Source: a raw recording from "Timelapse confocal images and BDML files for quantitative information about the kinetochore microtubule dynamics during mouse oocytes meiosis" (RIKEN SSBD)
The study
Live mouse oocytes are imaged in meiosis I to ask how Aurora B/C kinase and PP2A-B56 phosphatase regulate the attachment of kinetochores to microtubules.

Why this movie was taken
It is one recording of a series on kinetochores and chromosomes in an experiment with the Aurora B/C inhibitor AZD1152. Green is mEGFP-CENP-C (kinetochores); red is H2B-mCherry (chromosomes). Microtubules are not labelled. The archive labels the whole series as AZD1152-treated, but it may include untreated controls, so this oocyte's treatment is unsure; dose and time of addition are unknown. Single panel: a maximum projection of 17 confocal planes 1 µm apart, so depth is lost. The field is about 30 µm wide around the chromosomes (0.059 µm per pixel), not the whole oocyte. There are 151 time points; the interval and real times are unknown. Five segments were joined, and the file order was reversed so that time is thought to run forwards. The field seems to be re-centred during imaging: sudden whole-field shifts are probably not chromosome movement, and chromosomes can leave the imaged volume. Display contrast is fixed, with no registration or bleaching correction; faint speckle is noise.

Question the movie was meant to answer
How do the kinetochores and chromosomes of this oocyte change in position and arrangement over meiosis I?

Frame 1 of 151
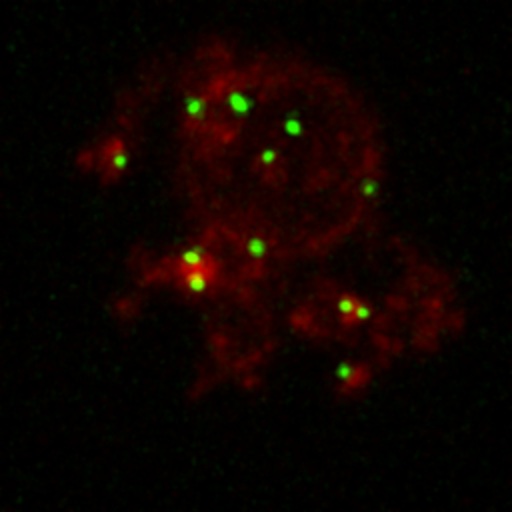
A mouse oocyte enters meiosis I with 20 bivalents, each a pair of homologues held together by crossovers and arm cohesion. Each homologue's two sister kinetochores normally act as one unit, so 40 units must be captured by a spindle that self-organises without centrosomes. Known work shows that Aurora B/C phosphorylates outer-kinetochore proteins and destabilises microtubule attachments, while PP2A-B56 opposes this and lets attachments stabilise. AZD1152 would shift that balance, though this oocyte may be an untreated control. Microtubules are unlabelled, so attachment must be inferred from CENP-C and H2B positions.

The oocyte appears to be still in prophase arrest, or only just leaving it. Its chromatin is decondensed: H2B forms faint, cloudy territories and a rim roughly 11 µm across around a dark interior, probably the nucleolus with chromatin wrapped over it. CENP-C marks only about 12 foci, several along or over this rim and others in denser chromatin patches. Centromeres are probably clustered in shared heterochromatin, as is usual in germinal-vesicle oocytes, though overlap in projection or centromeres outside the volume could also lower the count. No individual bivalents or spindle-like order are visible, and the scatter fits centromeres positioned by nuclear architecture rather than microtubules.

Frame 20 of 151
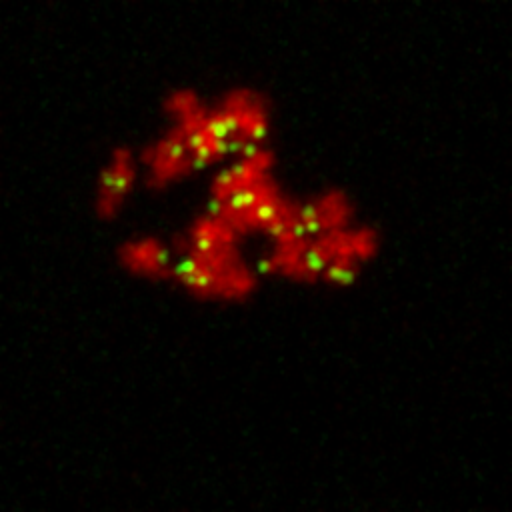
The oocyte has left prophase arrest and is resuming meiosis. Its nuclear architecture stays largely intact at first. Then the larger CENP-C foci on the nucleolar rim break into smaller ones while the rim is still present, which supports the earlier idea of clustered centromeres. The rim is next lost within a few frames as H2B brightens and compacts from about 23 to 16 µm across. The likely cause is rising CDK1 activity driving condensin loading, nucleolar disassembly and nuclear envelope breakdown, though no envelope marker shows the last directly.

About 30 foci now resolve across the condensed mass, with overlap probably hiding others. One isolated elongated H2B body carries two CENP-C foci under 1 µm apart, probably a single bivalent with no obvious stretch between its homologous kinetochores. Kinetochores are spread through the chromatin without a plate or two opposed rows, as expected early in prometaphase. Early microtubules or actin could be gathering the chromosomes. Condensation proceeds either way, so treatment status stays open.

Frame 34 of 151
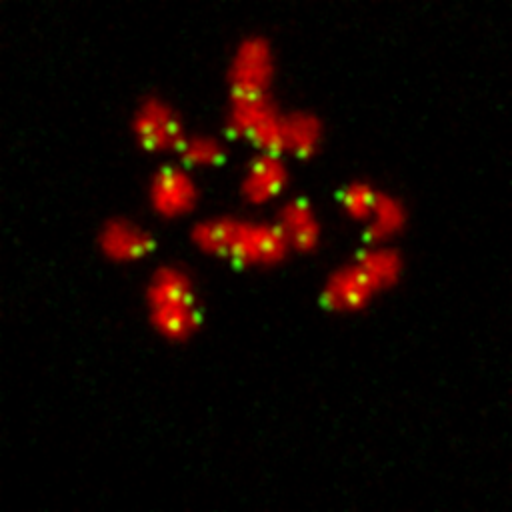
The chromosomes now individualise and spread, as expected in prometaphase when a growing microtubule mass pushes bivalents onto its surface. The chromatin first stays joined while its kinetochores regroup, then breaks into clusters and quickly into separate short bodies, widening from about 16 × 12 to 18 × 18 µm. They move apart relative to each other, so field re-centring cannot explain it. About 39 CENP-C foci now resolve, close to the expected 40, which supports the earlier view that overlap hid some.

Many peripheral bivalents point their kinetochores inward and their arms outward. In other mouse oocytes, lateral contacts with microtubules and polar ejection forces on the arms produce this arrangement, and probably do here. Further condensation may also help separate them.

Several outer bodies carry neighbouring foci on the same inward side, so stable biorientation seems unlikely for them. The early isolated bivalent's foci separated to about 2 µm, then closed again: brief pulling or rotation in projection. Treatment status remains open.

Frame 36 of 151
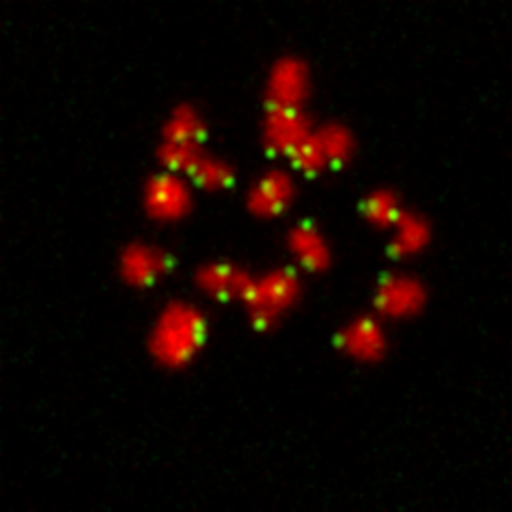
The bivalents are probably being pushed further onto the surface of a microtubule mass, with the incomplete ring enclosing a clearer centre. After subtracting a shared shift of the whole set, the lower central cluster has moved about 1.5 µm outward, widening its gap from the central body from about 1 to 2.5 µm. The full set still spans about 18 µm, so this is rearrangement rather than further spreading.

The inward-facing arrangement strengthens. Two joined outer bodies separate, each with its CENP-C pair on the inner side, and on the opposite flank a large mass of several bivalents turns so that its foci gather along its inner edge. Known work describes a prometaphase belt in mouse oocytes, formed as bivalents move along the surface of a spherical spindle (PMC12457643). This could be such a belt seen near end-on, though in projection chromosomes on a ball would look similar.

One small inner bivalent keeps its two kinetochores at opposite ends, about 2.3 µm apart. That would fit early biorientation or just a lateral contact. Nothing here distinguishes treatment.

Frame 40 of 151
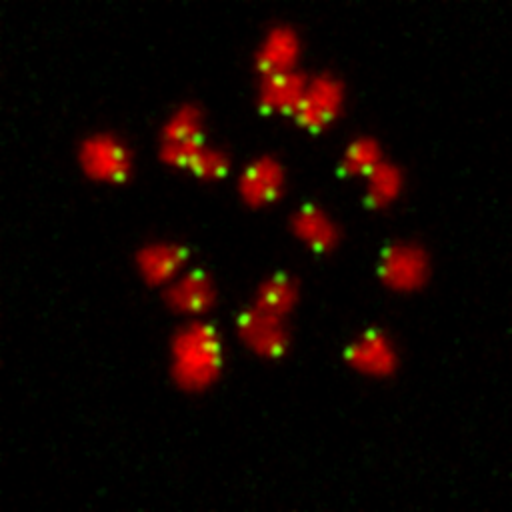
The bivalents are still being driven outward and apart, now enlarging the whole array from about 18 to 21 µm, which fits continued growth of a microtubule mass beneath them. About 40 CENP-C foci resolve, matching 20 bivalents, so the full set is probably still in view.

One outer bivalent steadily moves about 4 µm away from its neighbouring cluster. Its two kinetochores, first overlying the chromatin, end up along its inner edge. It has probably rolled or slid over the spindle surface, with lateral kinetochore contacts below and polar ejection forces on its arms. Another bivalent leaves the lower central group and comes to lie beside an outer neighbour, so these are individual movements.

In the lowest bivalent of that group, the foci gradually separate from about 1.9 to 2.7 µm. This could be early opposed pulling or rotation in projection. The elongated inner bivalent holds about 2.3 µm, while many outer pairs still face inward. The oocyte remains in prometaphase, and its treatment stays unresolved.

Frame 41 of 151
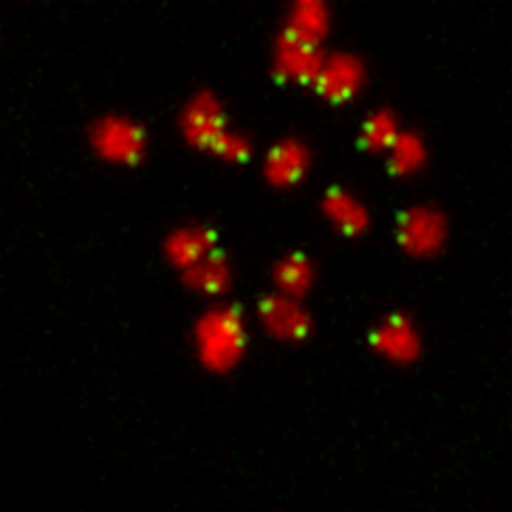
The bivalents keep their prometaphase arrangement, with only small individual adjustments. Most of the apparent travel is a shared shift of about 1.8 µm, probably re-centring or drift. It pushes part of the topmost chromatin out of view, but its CENP-C foci remain.

After subtracting that shift, two outer neighbours on one flank move about 1 µm apart, probably by sliding in different directions over the presumed spindle surface. Opposite them, two bivalents draw together until their chromatin touches, narrowing the gap between facing kinetochores from about 1.6 to 1.1 µm. Such unsynchronised motion fits lateral or short-lived attachments, though rotation or a change in depth could contribute.

The elongated inner bivalent holds about 2.3–2.4 µm between its kinetochores, and the lowest central one about 2.5–2.6 µm, so neither shows further stretching. Many outer pairs still face inward. One step cannot establish biorientation or drug treatment.

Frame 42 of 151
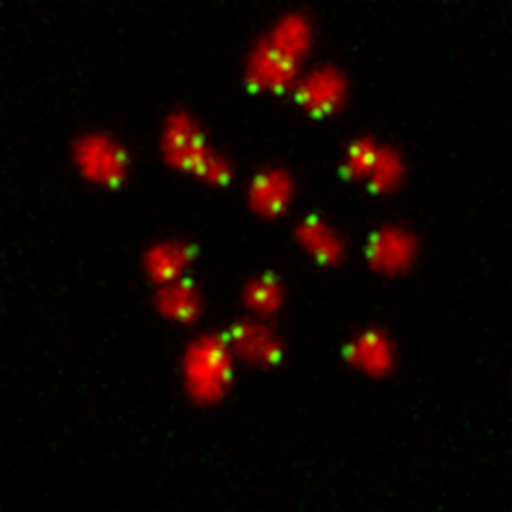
The bivalents stay in their loose prometaphase arrangement while neighbours change partners, as expected if lateral or short-lived attachments still let each one slide separately. Most of the travel is another shared shift of about 1.8 µm, which brings the topmost chromatin back into view and supports re-centring or drift over real loss.

The flank pair that had just drawn together parts again, with its facing kinetochores going from about 1.1 to 1.9 µm apart, so that approach was transient, not lasting association. Nearby, the large lower chromatin mass and the lowest central bivalent converge: their facing kinetochores close from about 1.7 to 0.8 µm. One outer pair on the opposite flank narrows from about 1.2 to 0.8 µm, probably by rotation in projection.

The elongated inner bivalent (about 2.4 µm) and the lowest central one (about 2.6 µm) hold their spans even as the latter meets its neighbour. That fits a stable internal linkage, but not necessarily biorientation. Treatment remains unresolved.

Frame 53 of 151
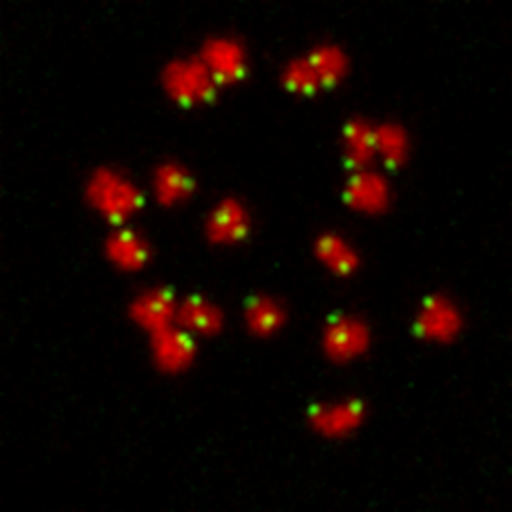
The bivalents are still sliding individually over what is probably a growing microtubule mass. Those on one side circulate by about 10–30° while the lower opposite flank moves the other way, so this is not simply whole-spindle rotation. The array widens from about 20 to 22 µm.

Partners keep changing. The lowest central bivalent leaves its chromatin neighbour, ends about 10 µm away, and joins the outer rim. Its kinetochores stay about 2.5 µm apart, both on the inner side with chromatin bowed outward, which fits kinetochore contacts below and ejection of the arms rather than firm biorientation. A central bivalent passes the elongated inner one, travelling about 9 µm toward the periphery, fastest mid-interval. Two clusters also resolve into separate bodies.

The elongated bivalent's kinetochores do not close steadily: their spacing fluctuates between about 1.6 and 2.4 µm, and its short final value follows 2.3 µm only one step earlier. Such swings fit tilt in depth or an intermittent pull, so they neither establish nor rule out biorientation. About 38 foci resolve and no plate has formed; treatment remains unresolved.

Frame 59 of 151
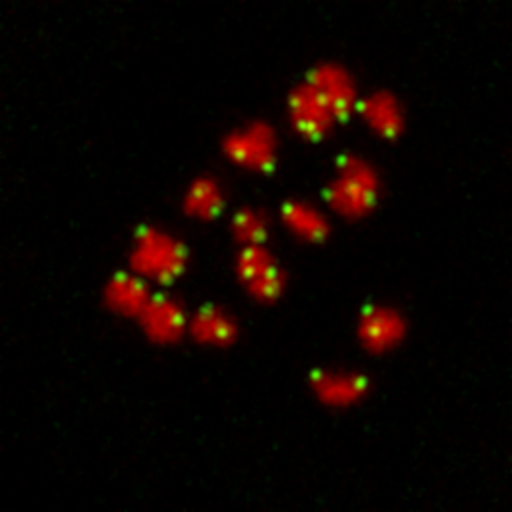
The bivalents are starting to gather into a band, probably because the microtubule mass beneath is becoming bipolar and drawing them toward its equator. The ring collapses mainly along one direction: measured between chromatin centres, the array keeps a length of about 18 µm, but all except two bivalents now fit within about 7–8 µm of width, down from about 20. Most narrowing comes in the later half. A belt tilting edge-on could contribute, but neighbours also change positions individually.

Kinetochore pairs increasingly share an axis across the band, as expected if opposed pulling is beginning. The elongated bivalent's span recovers from about 1.6 to 2.4 µm, so its earlier closure was probably tilt or temporary loss of tension. Two bivalents lag several micrometres to one side, kinetochores still facing inward, so they are probably not bioriented.

About 40 foci now resolve; the central body noted earlier was two overlapping bivalents. Treatment remains unresolved.

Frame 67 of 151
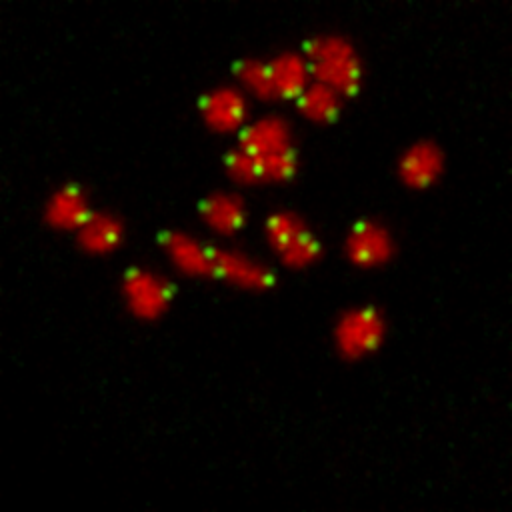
The presumed bipolar spindle is sorting its bivalents unevenly. Most central ones line up for opposed pulling while others leave the band, so alignment is not yet stable. About 14 bivalents form an irregular band roughly 14 µm long, with most kinetochore pairs pointing across it on similar axes. That strengthens the case for early biorientation, though tension is not measured.

Six bivalents now lie off the band, three per side, compared with two earlier. One detaches early from the lower-left end and two neighbours later trail it. On the opposite side, another leaves the upper band and one earlier laggard persists. The bowed laggard overlaps a band-end bivalent; afterwards an elongated bivalent with kinetochores 3 µm apart lies in the band and a rounder one outside. They probably exchanged places, but the overlap obscures identities.

Mono-oriented or changing attachments could carry these bivalents poleward, perhaps as the spindle elongates. Normal error correction and Aurora inhibition both remain possible.

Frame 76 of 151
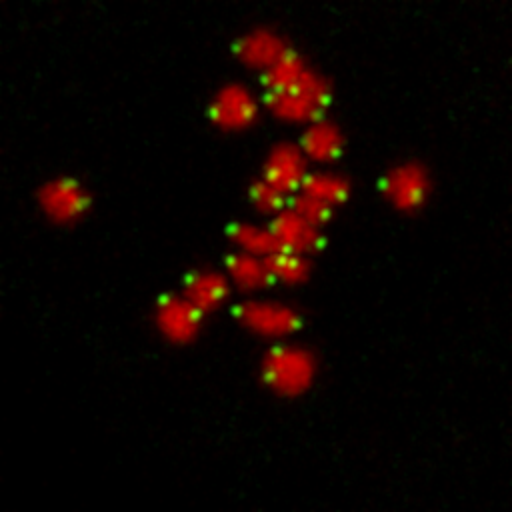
The presumed bipolar spindle is recovering alignment: its bivalents gather into a straighter, more continuous band about 16 µm long, and several outliers return. Most kinetochore pairs still lie across the band, and one elongated bivalent near its lower end holds about 3.5 µm between its kinetochores, which supports sustained opposed pulling.

The lowest outlier first stays far to one side, then moves rapidly to the band's lower end. Both its kinetochores are on the band-facing side, as if sliding along microtubules before biorientation. Two lower-left laggards now sit beside the band with axes parallel to its members. One right-hand outlier overlaps its neighbour and is then lost from that side. Some 40 foci still resolve, so it probably rejoined the band, but its path is unclear.

One bivalent remains about 13 µm to the left, probably near a pole, with both kinetochores facing the spindle. Its right-hand counterpart now points one kinetochore toward the band. These returns suggest attachments can still change, but do not settle treatment.

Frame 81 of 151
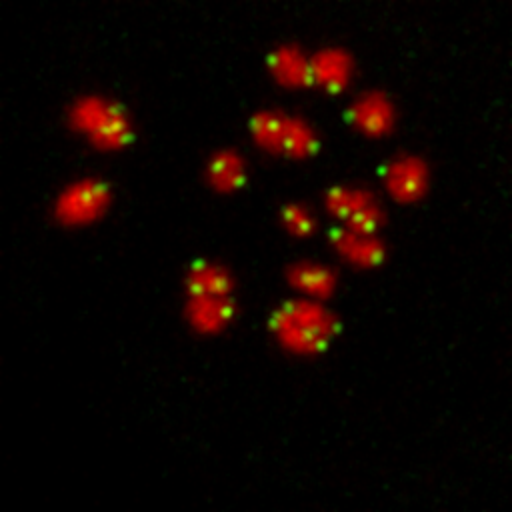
The presumed bipolar spindle loses part of its alignment. The band first straightens, then loosens into separated groups with a gap near its middle, so the earlier recovery was only transient.

Two bivalents leave for the side of the left-hand outlier, too far for the shared rightward shift of about 1.5 µm to explain. One leaves mid-band early and travels about 10 µm. The bivalent that had just reached the lower end moves steadily around the lower flank, ending about 16 µm away, so its arrival was not lasting biorientation. All three now keep both kinetochores on their inner side, roughly converging. This would fit chromosomes lying around a pole with both kinetochores engaging it, or lateral contacts.

The right-hand outlier draws closer to the band, but an upper bivalent spreads outward. One elongated bivalent still spans about 2.8 µm, so opposed pulling probably persists for some. Continuing turnover and faulty orientation suit either normal prometaphase or Aurora inhibition.

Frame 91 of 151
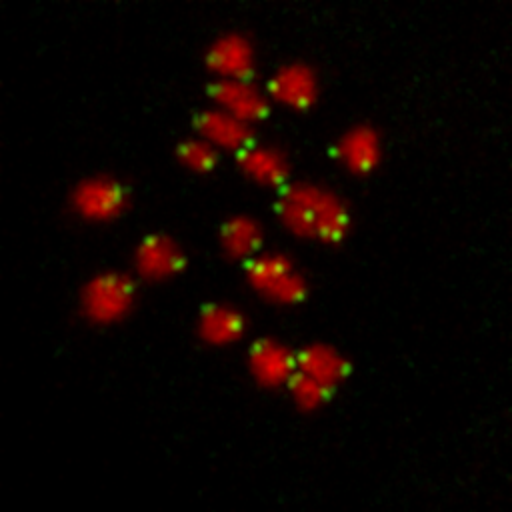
The presumed bipolar spindle partly restores alignment, though attachment is still uneven. The band first opens into a loose ring, then its bivalents regroup into a staggered chain that lengthens from about 16 to 20 µm. Tilt of a curved belt could contribute, but individual bivalents also change neighbours. Near the upper end, several pairs now lie parallel across the band, two spanning about 3.2–3.3 µm, which strengthens the case for opposed pulling there.

On the left, the overlapping outliers separate mid-interval. One probably moves inward and now has kinetochores about 2.1 µm apart, on an axis like the band's. The two remaining outliers still hold both kinetochores on the band-facing side. This would fit one bivalent leaving a pole-proximal position through lateral transport or a changed attachment while its neighbours stay mono-oriented. On the right, two touching bivalents also part, leaving one outside the band.

About 40 foci suggest the full set persists, with no homologue separation evident. Treatment remains unresolved.

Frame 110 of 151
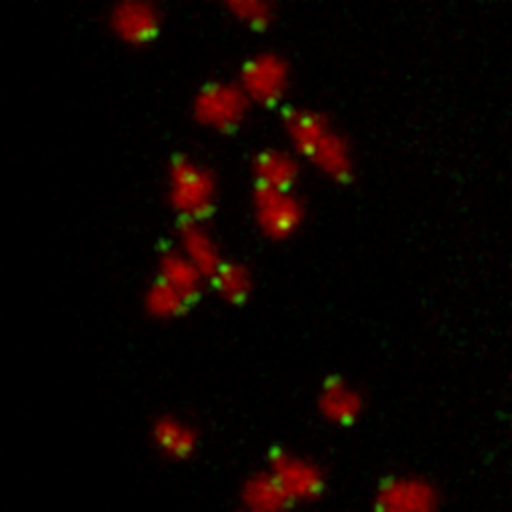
The presumed bipolar spindle fails to hold its bivalents at the equator, and the band breaks up. It first draws out into a staggered chain while the whole array lengthens from about 22 to 30 µm, already by mid-interval. The chain then breaks up without the array growing much longer, leaving a gap of about 6 µm between two groups. Spindle elongation or a change in tilt could contribute.

Many kinetochore axes swing by about 40°, mostly in the later half, while remaining nearly parallel to one another, so the spindle has probably rotated. They now run within about 20° of the array's length, having started across it, which suggests that bivalents are scattered toward both poles, not simply spread along a plate. Those at the upper-left and lower-right extremes keep both kinetochores facing inward. One probably rolled around the lower end, passing its neighbour with its kinetochores inward throughout, as expected from lateral sliding or mono-orientation.

Several bivalents still hold opposed kinetochores, so homologue separation is not evident. Only about 35 foci remain because the extremes leave the field. Failed alignment fits Aurora inhibition but does not prove it.

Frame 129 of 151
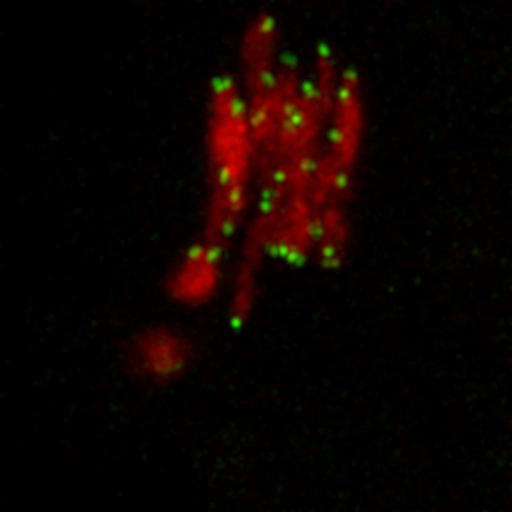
The presumed bipolar spindle first restores alignment, then pulls its bivalents sharply apart, probably at anaphase I onset. Scattered bivalents gradually return from both sides into a plate about 13 µm wide, with opposed kinetochore rows roughly 6 µm apart. The earlier breakup was therefore reversible.

The change that follows is abrupt. The plate narrows to about 9 µm, and its chromatin draws into long strands along the kinetochore axis. The outermost CENP-C foci lie about 16–17 µm apart. Separase probably has begun releasing arm cohesion, although chromatin still bridges the middle and many kinetochores trail, so extreme stretching without full homologue separation remains possible.

Two bivalents stay compact on one poleward side; the nearer clearly keeps both kinetochores facing the spindle, probably mono-oriented. On the opposite side, another compact bivalent leaves the field just before the stretch, so at least two, perhaps three, are unaligned when it begins. Proceeding with them unaligned fits Aurora inhibition weakening error correction or the checkpoint, but untreated mouse oocytes also tolerate some misaligned bivalents (PMC3898714).

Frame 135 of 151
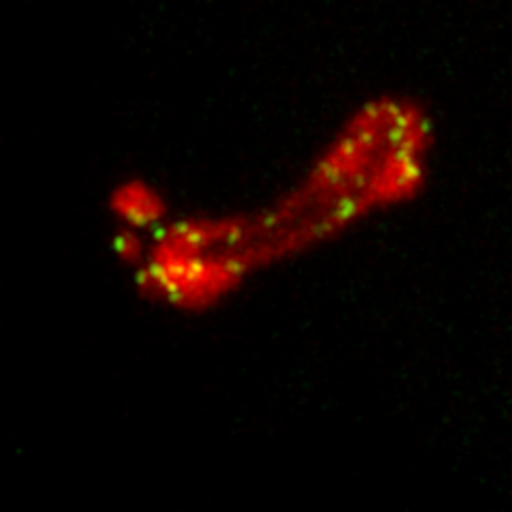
The oocyte now carries anaphase I forward, but its chromosomes separate untidily. The spindle first appears to rotate by roughly 50–60°, mostly within two steps, swinging one end toward the cell edge. The chromatin narrows from about 9 to 4–5 µm and stretches into parallel strands whose outermost CENP-C foci reach about 21–22 µm apart. H2B then drains from the middle into two end masses about 13 µm apart, each with at least a dozen foci. This strengthens the case for separase releasing arm cohesion.

Faint cytoplasmic fluorescence, probably unbound reporter, outlines the oocyte. Its edge begins to bulge around the set nearer the surface, as if a polar body is starting to form. A thin, bent bridge still holds several CENP-C foci, so some chromosomes lag, probably because of residual arm linkage or attachment to both poles. Spindle-midzone compression or a cleavage furrow could be squeezing it.

The nearer unaligned bivalent appears to merge with the surface-side set; the farther one stays just outside it, kinetochores inward. Another compact body appears beyond the opposite end and docks there, perhaps the bivalent that had left the field. Whole bivalents may therefore travel with both sets, risking aneuploidy. Weakened Aurora-dependent correction could explain this, but treatment remains unproven.

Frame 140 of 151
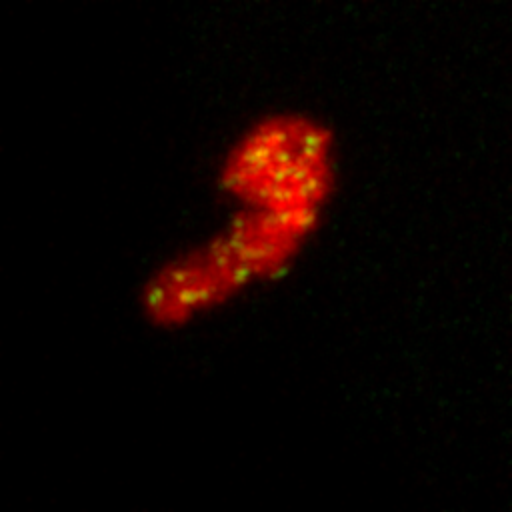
The oocyte's anaphase I separation stalls and then reverses, while a polar-body-like bulge forms and starts to collapse. Faint cytoplasmic fluorescence shows the surface-side chromosome set pushed into a lobe roughly 16 µm across, with a waist of about 12 µm beside the chromatin bridge. The bridge pinches to about 1.5 µm there with CENP-C foci still in it, so trailing chromosomes never clear the middle. The waist suggests a cleavage furrow, though no membrane or actin marker confirms it.

The two sets stay about 13 µm apart until frame 138. They then draw together in the last two steps, to about 8 µm, as the lobe sinks back toward the main cell. The bridge becomes a thick, bent column of chromatin holding many foci. Tilt in depth could shorten the column, but would not so easily explain the refilled middle and the lost waist together.

Probably the furrow and spindle midzone fail, and unresolved arm linkages may help recoil. Mouse oocytes with blocked Aurora B/C function begin to extrude a polar body, fail cytokinesis and retract it (PMC3937256). This fits drug treatment better than earlier events did, without proving it. The farther unaligned bivalent joins the surface-side set early on.

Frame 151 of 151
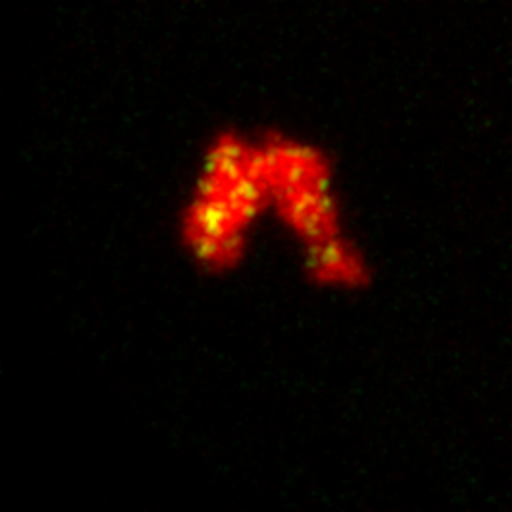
The oocyte's two chromosome sets do not separate again; they settle into one continuous chromatin mass inside a cell that rounds up. Polar body extrusion has therefore probably failed, not just paused. Faint cytoplasmic fluorescence shows the bulge merging back until the edge is smoothly curved, with the chromatin well inside it. The bent column folds abruptly at first, probably with some rotation, and shortens to about 10–12 µm. H2B becomes denser with little change in its total signal, as compaction or stacking in depth would cause. Late on, the mass opens into an arch whose limbs stay joined at the top, with a gap of about 4 µm between their tips. CENP-C foci lie along both limbs and across the join, so chromosomes still occupy the former middle.

Probably, the failing midzone no longer holds the sets apart, and remaining microtubules are rearranging the chromatin, perhaps around a re-forming spindle; tilt could also reveal the arch. The chromatin stays condensed, with no sign of a nucleus re-forming. Retraction of the polar body with all chromosomes kept in one cell is the outcome reported when Aurora B/C is blocked in mouse oocytes (PMC3937256), but the treatment of this one is still unconfirmed.

